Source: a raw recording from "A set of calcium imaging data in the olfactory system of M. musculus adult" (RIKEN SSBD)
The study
In vivo two-photon GCaMP imaging at several levels of the adult mouse olfactory system, comparing activity during nasal airflow and during odors at several dilutions.

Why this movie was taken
It is one trial of a series that includes odor and increased-airflow trials; it was not chosen for what it shows and may be uneventful. It shows olfactory bulb glomeruli, with signal inferred to come from mitral/tufted cell dendrites (GCaMP variant not recorded). The odor, amyl acetate 1:2000, is inferred from the file label; artificial sniffing, one cycle per 0.6 s, is also inferred. Stimulus times are not recorded: onset at about 43 s is inferred from sampled trials of the series, and the end is unknown. Both panels show the same 437 x 24 µm strip. Top: fluorescence (gray), lightly smoothed. Bottom: dF/F against the mean of 36-41 s, blurred 4 µm: black no change, red +30%, yellow +80%, white +150% or more, blue -25%, cyan -50%. 263 frames, 0.106 s apart, each the mean of 3 scans, cover 36.0-63.8 s of a 70 s recording. Motion and bleaching are not corrected.

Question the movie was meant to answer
Does fluorescence in the strip change around the inferred odor time or with the sniff cycle, and if so where, in which direction and for how long?

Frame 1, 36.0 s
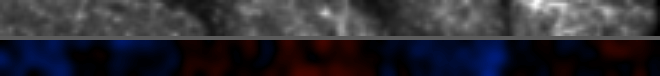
The strip crosses the glomerular layer of the olfactory bulb. About four patches of dendritic neuropil, probably separate glomeruli, are divided by darker gaps where periglomerular cell bodies or vessels would lie. From other work, each glomerulus gathers axons of sensory neurons expressing one odorant receptor. Those axons release glutamate onto mitral and tufted cell tufts, while periglomerular and short-axon cells inhibit the tufts and the axon terminals. Calcium entering the depolarised tufts brightens GCaMP. Airflow alone can drive this circuit, because some sensory neurons respond to mechanical pressure, so glomeruli may follow the inferred 0.6 s sniff before any odor comes. The trial asks whether dilute amyl acetate adds excitation, suppresses this activity or changes its timing.

The tufts are now near their resting average, about 7 s before the inferred odor onset. The dim glomerulus at one end and the one beside the brightest sit slightly below their own means, while the glomerulus between them and part of the brightest sit slightly above. Because the baseline averages roughly eight sniffs, these opposite offsets could reflect different sniff phases, but spontaneous activity, noise or slight tissue movement would look the same in one frame. Resting brightness probably reflects GCaMP level and tuft density as much as calcium.

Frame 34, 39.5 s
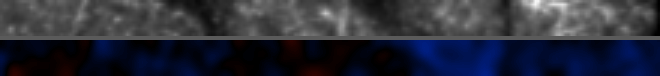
Before the inferred odor onset the brightest glomerulus is already following airflow. Its tufts rise and fall by about 5% once every 0.6 s, the inferred sniff period, so its lows at 38.3 and 39.5 s and its high at 39.0 s are points on one regular rhythm. Each cycle covers its whole neuropil and stops sharply at the dark gap, as expected when one receptor's axons deliver a small volley to shared tufts at each inhalation. In other recordings, sensory axons and mitral and tufted cells also lock to sniffing without odor, partly through mechanosensation (PMC7378796). The dim end glomerulus shows a weaker version of the rhythm, about 3%.

The glomerulus beside the brightest one behaves differently. It rises to about 10% above its mean by 36.7 s, drifts down unevenly and is 8% low by 39.5 s, with no fixed relation to the sniff. Slow spontaneous input or tuft bursting, shaped by local inhibition, could cause this. The neuropil texture stays in place, so large lateral movement is not the source. Any odor response must outlast or exceed these swings.

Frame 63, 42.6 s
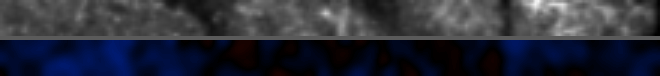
The glomeruli are still in their pre-odor state by the inferred timing, and three of the four keep time with the sniff. The brightest one repeats its 0.6 s cycle, with highs near 41.5, 42.1 and 42.8 s and lows between them, so its low at 42.6 s is a trough of that rhythm and not odor suppression. The dim end glomerulus follows about 0.07 s later, at about 3%. The middle glomerulus shows a very small rhythm, just over 1%, in opposite phase. Receptor-specific airflow sensitivity and local inhibition could set such different phases, although the middle glomerulus's rhythm is so small that slight axial movement could also produce it.

The glomerulus beside the brightest one does not hold a sniff phase. Its tufts are about 9% low at 40.0 s, 4% high at 40.6 s, low again by 41.0 s and near baseline by 42.6 s. Moments one sniff apart have opposite signs there, so slower, irregular input or spontaneous bursts probably dominate in this glomerulus.

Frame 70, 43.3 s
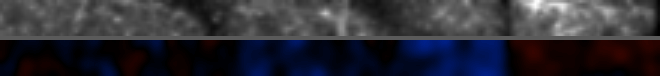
The glomeruli have reached the inferred odor onset without a clear odor-evoked rise. Tufts in the glomerulus beside the brightest one leave baseline after 42.8 s, are about 7% low by 43.0 s and about 8% low at 43.2-43.3 s. Less calcium entry, through lost excitatory drive or periglomerular inhibition recruited by early odor input, could cause this. Still, the dip is no deeper than the pre-odor one at 40.0 s, so it counts as suppression only if it persists.

The brightest glomerulus completes another sniff cycle, high at 42.8 s, low at 43.0 s and high again at 43.3 s, on the schedule it has kept since the start. The inhalations therefore continue unchanged as odor is expected. The dim end glomerulus sags to about 5% below its mean on average, touches 8% low at 43.1 s and returns to baseline by 43.3 s. That sag is only slightly outside its usual range. The steady sniff timing and the neighbor's independent decline argue against one uniform brightness change.

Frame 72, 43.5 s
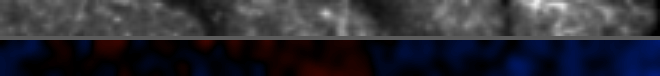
The apparent suppression beside the brightest glomerulus is already fading, so no sustained odor response is visible about half a second past the inferred onset. Its tufts stay about 7% low at 43.4 s, then recover to about 3% low by 43.5 s. The middle glomerulus, about 4% low at 43.3 s, returns sooner and becomes slightly raised near its bright process. Renewed excitatory drive or waning periglomerular inhibition could produce these recoveries, but they remain within the pre-odor range, and the middle one's change also suits its small rhythm in opposite phase to the brightest glomerulus.

The brightest glomerulus slips from about 3% above to about 5% below baseline, which is the falling half of its usual sniff cycle. Its lows near 42.5 and 43.0 s and the present fall keep the 0.6 s spacing. A rhythm this regular is better explained by airflow-driven volleys than by the animal's own breathing, which artificial sniffing normally separates from nasal airflow.

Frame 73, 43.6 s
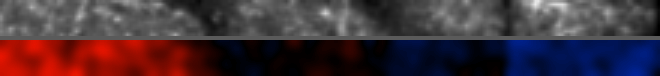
The first candidate odor response appears, and it is excitatory and confined to one glomerulus. Within about 0.1 s, tufts of the dim end glomerulus go from baseline to about 22% above it, several times its earlier 3-5% swings. The rise fills the neuropil and fades at the dark gap before the middle glomerulus, which stays near baseline. Such a fast, shared rise fits a synchronous volley from one receptor's sensory axons, with glutamate depolarising many tufts at once and opening calcium channels and NMDA receptors. From other work, gap junctions and glutamate spillover help synchronise tufts. The neuropil texture brightens in place, which argues against movement.

The brightest glomerulus is about 9% low, at the trough of its sniff cycle and on schedule. The end glomerulus therefore takes off as a new airflow-driven rise is due, so a first odorized inhalation is plausible at about 0.6 s past the inferred onset. An airflow-driven or spontaneous burst is not excluded until the rise persists or recurs. The low in the brightest glomerulus needs no lateral inhibition, because it is timed like every earlier trough.

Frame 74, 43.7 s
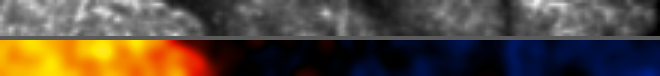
The dim end glomerulus is now strongly excited. Its tufts climb from about 22% to about 65% above baseline in one 0.1 s step, far beyond any pre-odor fluctuation. A larger rise than in the previous step suggests that calcium is still entering as sensory axons keep releasing glutamate, perhaps reinforced by tuft-to-tuft coupling, although GCaMP's own lag also spreads a brief volley over several frames. The response fills the neuropil somewhat unevenly and stops along the glomerulus's curved edge, as expected if one receptor's axons drive a shared set of tufts.

Timing and size favor amyl acetate as the cause. In a trial of this strip with increased airflow alone, the same glomerulus rose more slowly and peaked near 57%, while the middle and brightest glomeruli rose with it by nearly 20%. Here the middle one stays near baseline and the brightest is only starting up from its sniff trough, from about 9% to 5% low, so a general increase in airflow is unlikely. Any lateral inhibition would have to be delayed or too weak to detect.

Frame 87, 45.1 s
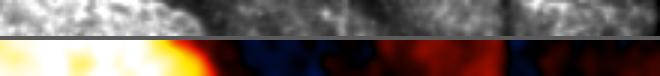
The end glomerulus turns its surge into a sustained excitation that is paced by the sniff. Its tufts reach about 120% above baseline by 44.0 s, pause there until 44.2 s, climb to about 145% at 44.5 s, dip to 128% at 44.8 s and are back at about 140% at 45.1 s. Steps and peaks about one sniff apart suggest a fresh glutamate volley at each inhalation, with GCaMP's slow decay smoothing the gaps. The response still ends at the same curved border.

The excitation is more than twice as large as this glomerulus's response in the increased-airflow trial, and here the middle and formerly brightest glomeruli do not join it. That makes amyl acetate the probable cause, not stronger airflow. The formerly brightest glomerulus simply continues its 5% sniff cycle.

The glomerulus beside it rises about 14% at 44.1 s, subsides to 2-3% by 44.6 s and is 13% up again at 45.1 s. This may be weak odor drive, but barely exceeds its largest pre-odor swing. The middle glomerulus is only about 2% low, too little to show lateral inhibition.

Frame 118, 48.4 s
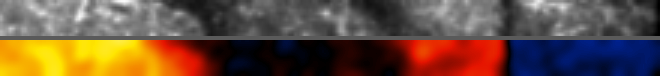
The end glomerulus is still excited, with one calcium peak per sniff riding on a slowly falling plateau. Its peaks decline from about 142% above baseline at 45.1 s to 101% at 48.1 s, and its troughs from 128% to about 72% at 48.4 s. Continuing but declining input fits this, probably through receptor adaptation in the nose, which accounts for glomerular habituation to prolonged odor in other work (PMC4585128), with inhibition of the axon terminals as a further possibility.

The odor also changes the timing. At rest these tufts peaked about 0.07 s after the formerly brightest glomerulus; now they peak with it or slightly before. The increased-airflow trial shows no such advance. In other work, mitral cells fire earlier in the sniff when excited by odor (PMC7378796), so stronger drive probably brings these tufts to threshold sooner.

The formerly brightest glomerulus keeps its sniff cycle, and its lows at 47.9 and 48.4 s are troughs. The glomerulus beside it stays raised, up to 16%, until about 46 s, returns to baseline, then jumps to about 27% between 48.0 and 48.4 s, unrelated to a fixed sniff phase. A sensory volley or tuft burst is plausible.

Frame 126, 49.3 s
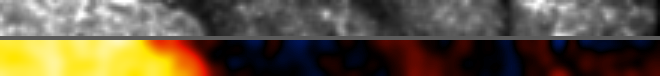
The end glomerulus is still being driven once per sniff. Its tufts climb from the 72% trough to about 97% above baseline at 48.7 s, sag to about 75% by 48.9 s and reach 99% again at 49.3 s. Each inhalation probably triggers a fresh glutamate volley that GCaMP's slow decay only partly smooths. These peaks match the one at 48.1 s, so the decline of the plateau has slowed.

The formerly brightest glomerulus rises from its trough to near baseline at 48.7 s, dips about 7% at 48.9-49.0 s and is about 3% above baseline at 49.3 s. The two glomeruli now peak together, which fits a common airflow clock reaching them through different receptors. The swing is about four times larger in percentage terms in the odor-driven glomerulus than at rest, while the airflow-only one has not changed its amplitude. That selectivity argues against tissue pulsation.

The glomerulus between it and the middle one peaks near 30% at 48.5 s and fades steadily to about 5%. That fits one brief burst followed by calcium clearance and GCaMP decay, without strong renewed drive at either peak.

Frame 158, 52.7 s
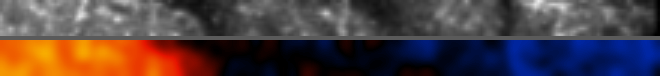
The end glomerulus's excitation keeps waning while its sniff rhythm persists. Peaks fall from about 99% above baseline at 49.3 s to 74% at 52.2 s and troughs from about 71% to 49%, so 51% at 52.7 s is the start of an upstroke and not a sudden loss. The sniff-averaged level slips from the mid-80s to about 60%. A decline this slow is far too gradual for one volley clearing, so sensory input is continuing but weakening, probably through receptor adaptation, presynaptic inhibition of the axon terminals or falling odor.

The formerly brightest glomerulus keeps a full-sized sniff cycle, but the cycle rides lower: its average sinks to about 5% below baseline between 50 and 52.7 s, with peaks near zero and troughs near 10%. This is a candidate for weak suppression, through lateral inhibition or reduced drive. Other work found little evidence that lateral inhibition causes such suppression (PMC8059884), and unchanged cycle size means each inhalation still reaches its tufts. The middle glomerulus stays near baseline, arguing against uniform bleaching, but local axial drift remains possible.

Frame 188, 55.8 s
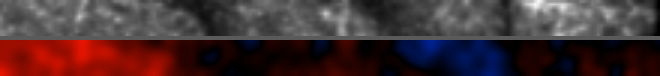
The end glomerulus first holds a stable plateau and then abruptly loses most of its excitation. From 52.9 to 55.3 s its tufts peak at about 72-77% above baseline and dip to 46-49% in every sniff, so the earlier decline has levelled off. After the peak at 55.3 s they fall as usual to about 40% by 55.6 s, but the next upstroke does not come and by 55.8 s they are at only about 20%, below any trough of the plateau. The formerly brightest glomerulus does begin its next upstroke, from 9% low at 55.6 s to 2% high, so the inhalation probably took place without odor-driven glutamate release. In the increased-airflow trial the same glomerulus also drops at about this time, which suggests a common stimulus end.

The fast fall shows that calcium clearance and GCaMP decay are quick, so continuing input must have maintained the plateau.

The glomerulus beside the formerly brightest one bursts alone to about 21% at 54.2 s and is back near baseline by 55 s, again suggesting brief, independent drive. The formerly brightest one still averages about 4% low.

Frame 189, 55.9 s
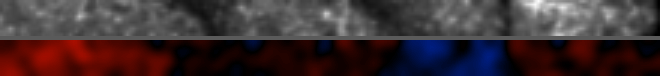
The end glomerulus keeps losing its excitation with no sign of a fresh volley. Its tufts slip from about 21% to about 13% above baseline within 0.1 s, unevenly but across the whole neuropil. After the peak near 77% at 55.3 s, this smooth continuing fall is what calcium clearance and GCaMP decay would give once glutamate release has stopped or become very weak.

The formerly brightest glomerulus reaches about 4-5% above baseline, a normal sniff peak at the expected moment. During the plateau the end glomerulus peaked together with it, so a volley is now overdue there although the airflow cycle has gone on. Odor ending is therefore more likely than a missed inhalation, though one cycle alone could still be a weak sniff for this receptor.

The glomerulus beside the formerly brightest one stays about 7% low, within its pre-odor range. Neither neighbor shows a clear rebound or release from inhibition as the end glomerulus quiets.

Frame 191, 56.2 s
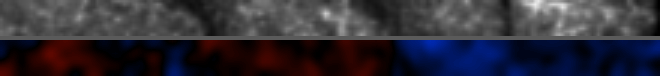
The end glomerulus has lost nearly all of its excitation. Its tufts fall from about 13% above baseline at 55.9 s to about 8% by 56.0 s, and sit near 3% by 56.2 s, with only patches still weakly raised. The fall is smooth, with no fresh rise, and fits remaining calcium being pumped out and GCaMP decaying after sensory axons stop releasing much glutamate. Because the tufts still peaked near 77% at 55.3 s, withdrawal of odor explains the ending better than slow receptor adaptation. They show no clear undershoot yet.

The formerly brightest glomerulus moves from about 5% above to about 4% below baseline, the falling half of a sniff cycle that peaked on time at 55.9 s. A whole airflow cycle has therefore passed without re-exciting the end glomerulus, which weakens the idea of a missed inhalation. The neighbor is about 9% low and the middle glomerulus about 4% raised. These two shifts are near pre-odor size and do not show a clear odor-offset response.

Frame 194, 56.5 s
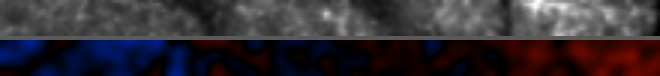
The end glomerulus has now slipped just below its pre-odor level, while the two glomeruli at the opposite end recover. Its tufts go from about 3% above baseline at 56.2 s to about 5% below it by 56.5 s, with patches near 10% low, so an undershoot is beginning. Lingering periglomerular inhibition, tuft afterhyperpolarisation or fatigued sensory axons could cause it, but it is still pre-odor sized, and bleaching could contribute.

The formerly brightest glomerulus climbs from about 4% low to 8% above baseline by 56.5 s, the next peak of its sniff cycle. This is the second inhalation after the collapse that fails to re-excite the end glomerulus, which favors odor withdrawal over a missed sniff. Its neighbor also returns from about 9% low to near baseline, but that glomerulus has not kept sniff time earlier, so the coincidence need not be airflow. The middle glomerulus settles near baseline.

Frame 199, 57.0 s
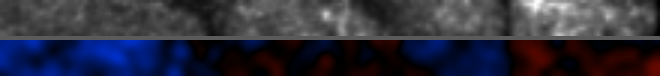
The end glomerulus stays quiet and its undershoot deepens. Its tufts go from about 5% to about 10% below their pre-odor level by 57.0 s, with patches near 15%. No fresh volley has come for more than a second, which makes a missed sniff unlikely and favors odor withdrawal. Lingering inhibition, afterhyperpolarisation or adapted sensory axons could hold calcium below rest. Bleaching built up during the response could also contribute, though the middle glomerulus stays near baseline or slightly raised, which argues against uniform dimming.

The formerly brightest glomerulus completes another sniff cycle: its tufts fall from 8% above baseline to about 5% low at 56.8 s, then are 4% up and rising at 57.0 s. The airflow drive has the same period and strength as before the odor, so the quiet in the end glomerulus is not due to a halt in sniffing. Its neighbor instead slides to about 5% low and does not join the second rise, as expected for a glomerulus that does not follow the sniff.

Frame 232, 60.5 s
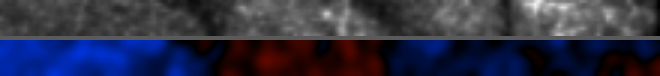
The end glomerulus is now held in a lasting undershoot. Its tufts settle at about 13% below their pre-odor level and are about 15% low at 60.5 s, with no fresh volley and no recovery, outlasting the pre-odor dips by seconds. The low covers the neuropil that was excited and fades near the same curved border. Its resting sniff rhythm has also shrunk to roughly a quarter of its earlier 3%, so airflow itself now drives these tufts only weakly. Adapted sensory axons losing their airflow drive fit both changes; prolonged periglomerular inhibition or afterhyperpolarisation could also contribute. Bleaching is less likely as the main cause, because the glomerulus was flat before odor and dims by the same 13% after its much smaller response in the increased-airflow trial. Axial drift remains possible.

The formerly brightest glomerulus keeps its full 5% sniff cycle throughout, so airflow has not stopped. The middle glomerulus becomes weakly raised, about 3% on average and up to 8% at 59.8 s, in pulses opposite in phase to it, while the neighbor stays about 5% low. Release from lateral inhibition is possible, but slight tissue drift could do the same.

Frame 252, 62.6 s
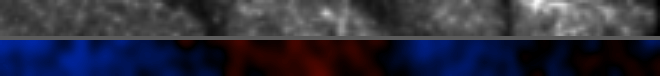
The formerly brightest glomerulus continues its airflow rhythm, while the odor-excited end glomerulus stays depressed. Tufts in the formerly brightest one dip by about 7-9% near 61.0, 61.6 and 62.2 s and return to about baseline or slightly above at 61.3, 61.9 and 62.5 s. This is the same 0.6 s sniff cycle seen since before the odor, and it fits a weak sensory volley at each inhalation.

Airflow is therefore continuing without re-exciting the end glomerulus, which supports odor withdrawal. Its tufts remain about 13-15% low until 62.3 s, then are nearer 10% low at 62.6 s. That could be a start of recovery, but one moment is within the flicker.

The middle glomerulus is weakly raised and pulses at the same period in opposite phase, up to about 7-8% at 61.0 and 62.2 s, when the formerly brightest one is lowest. A different airflow phase or inhibition timed by the sniff could produce this, and slight axial movement is not excluded. The neighbor stays about 7% low without a rhythm.

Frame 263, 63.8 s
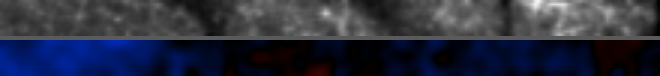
The end glomerulus remains depressed as the movie ends. Its tufts return to about 15% below baseline by 62.9 s and stay roughly 11-15% low through 63.8 s, so no recovery is established. This low has lasted about 7 s without a fresh volley. Adapted axons that have lost their airflow drive would explain both the low and the nearly absent sniff rhythm here; prolonged inhibition or afterhyperpolarisation may add to it. The level has been steady for over 5 s, which continuing bleaching would not produce.

The formerly brightest glomerulus ends in the sniff rhythm it has kept all along, low at 62.8 and 63.3 s and raised at 63.0 and 63.7 s. The middle glomerulus swings in opposition, raised at 62.7 and 63.3 s and near baseline at 63.0 and 63.7 s. Different airflow phases or local inhibition could produce this, and slight tissue tilt is not excluded for so small a signal.

Across the trial, only the end glomerulus shows a clear odor-timed excitation, from about 43.6 to 56 s, with a peak at every sniff.

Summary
Each olfactory bulb glomerulus gathers axons expressing one odorant receptor, whose glutamate depolarises mitral and tufted cell tufts. Calcium entry then brightens GCaMP, while local interneurons restrain both tufts and axons. Before the inferred odor onset (36-43 s), three of the four glomeruli already followed the 0.6 s sniff: the brightest by about 5%, the dim end one by about 3% and 0.07 s later, and the middle one by about 1% in opposite phase. The fourth, beside the brightest, drifted irregularly.

At 43.6 s the end glomerulus rose about 22%, then 65% by 43.7 s and about 145% by 44.5 s. The response filled its neuropil and stopped at its border, as expected for one shared receptor input. It peaked once per sniff on a plateau that declined, then levelled off with peaks near 75%. After a last peak at 55.3 s the next upstroke failed, and it was near baseline by 56.2 s, so a volley at each odorized inhalation probably sustained it. The tufts then settled about 13% below baseline to the end.

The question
Answered for this trial. The end glomerulus is excited from 43.6 to about 56 s, roughly 12 s, then low until at least 63.8 s. Amyl acetate is the probable cause: with increased airflow alone the same glomerulus peaked near 57% and decayed within seconds, and the middle and brightest glomeruli rose too, which they do not do here. Stimulus times are inferred, and this is one trial.

Sniff coupling is clear. The brightest glomerulus keeps a 0.6 s rhythm of unchanged size before, during and after odor. In the end glomerulus odor enlarges the rhythm from about 3% to 13% and moves its peak about 0.08 s earlier; afterward it shrinks to about 1%. No other glomerulus shows a clear odor response; the brightest one's average sinks about 5% at 50-53 s and recovers by 56 s, but sags about 3% again late without odor.

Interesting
1. Odor advances the end glomerulus within the sniff, from about 0.07 s behind the formerly brightest one to level with it. Stronger drive reaching threshold sooner is plausible, as reported for mitral cells (PMC7378796). The shift is clear here; it is absent in the increased-airflow trial, but GCaMP kinetics could distort it. Test with several odors and dilutions, measured airflow and axon imaging.

2. The end glomerulus stays low and nearly stops following airflow for over 7 s after its response. Sensory adaptation would explain both, with moderate confidence; inhibition, afterhyperpolarisation or axial drift remain possible. Bleaching is unlikely as the main cause, because the low is flat and just as deep after the smaller airflow response. Test with a calcium-insensitive reference label, longer recordings and GABA receptor blockers.

3. The glomerulus beside the formerly brightest one ignores the sniff but bursts to about 30% at 48.5 s and 21% at 54.2 s, fading within about a second. It also bursts, at another time, in the increased-airflow trial, so spontaneous tuft bursting is more likely than odor drive. Test whether bursts recur in blank trials or survive nostril occlusion.

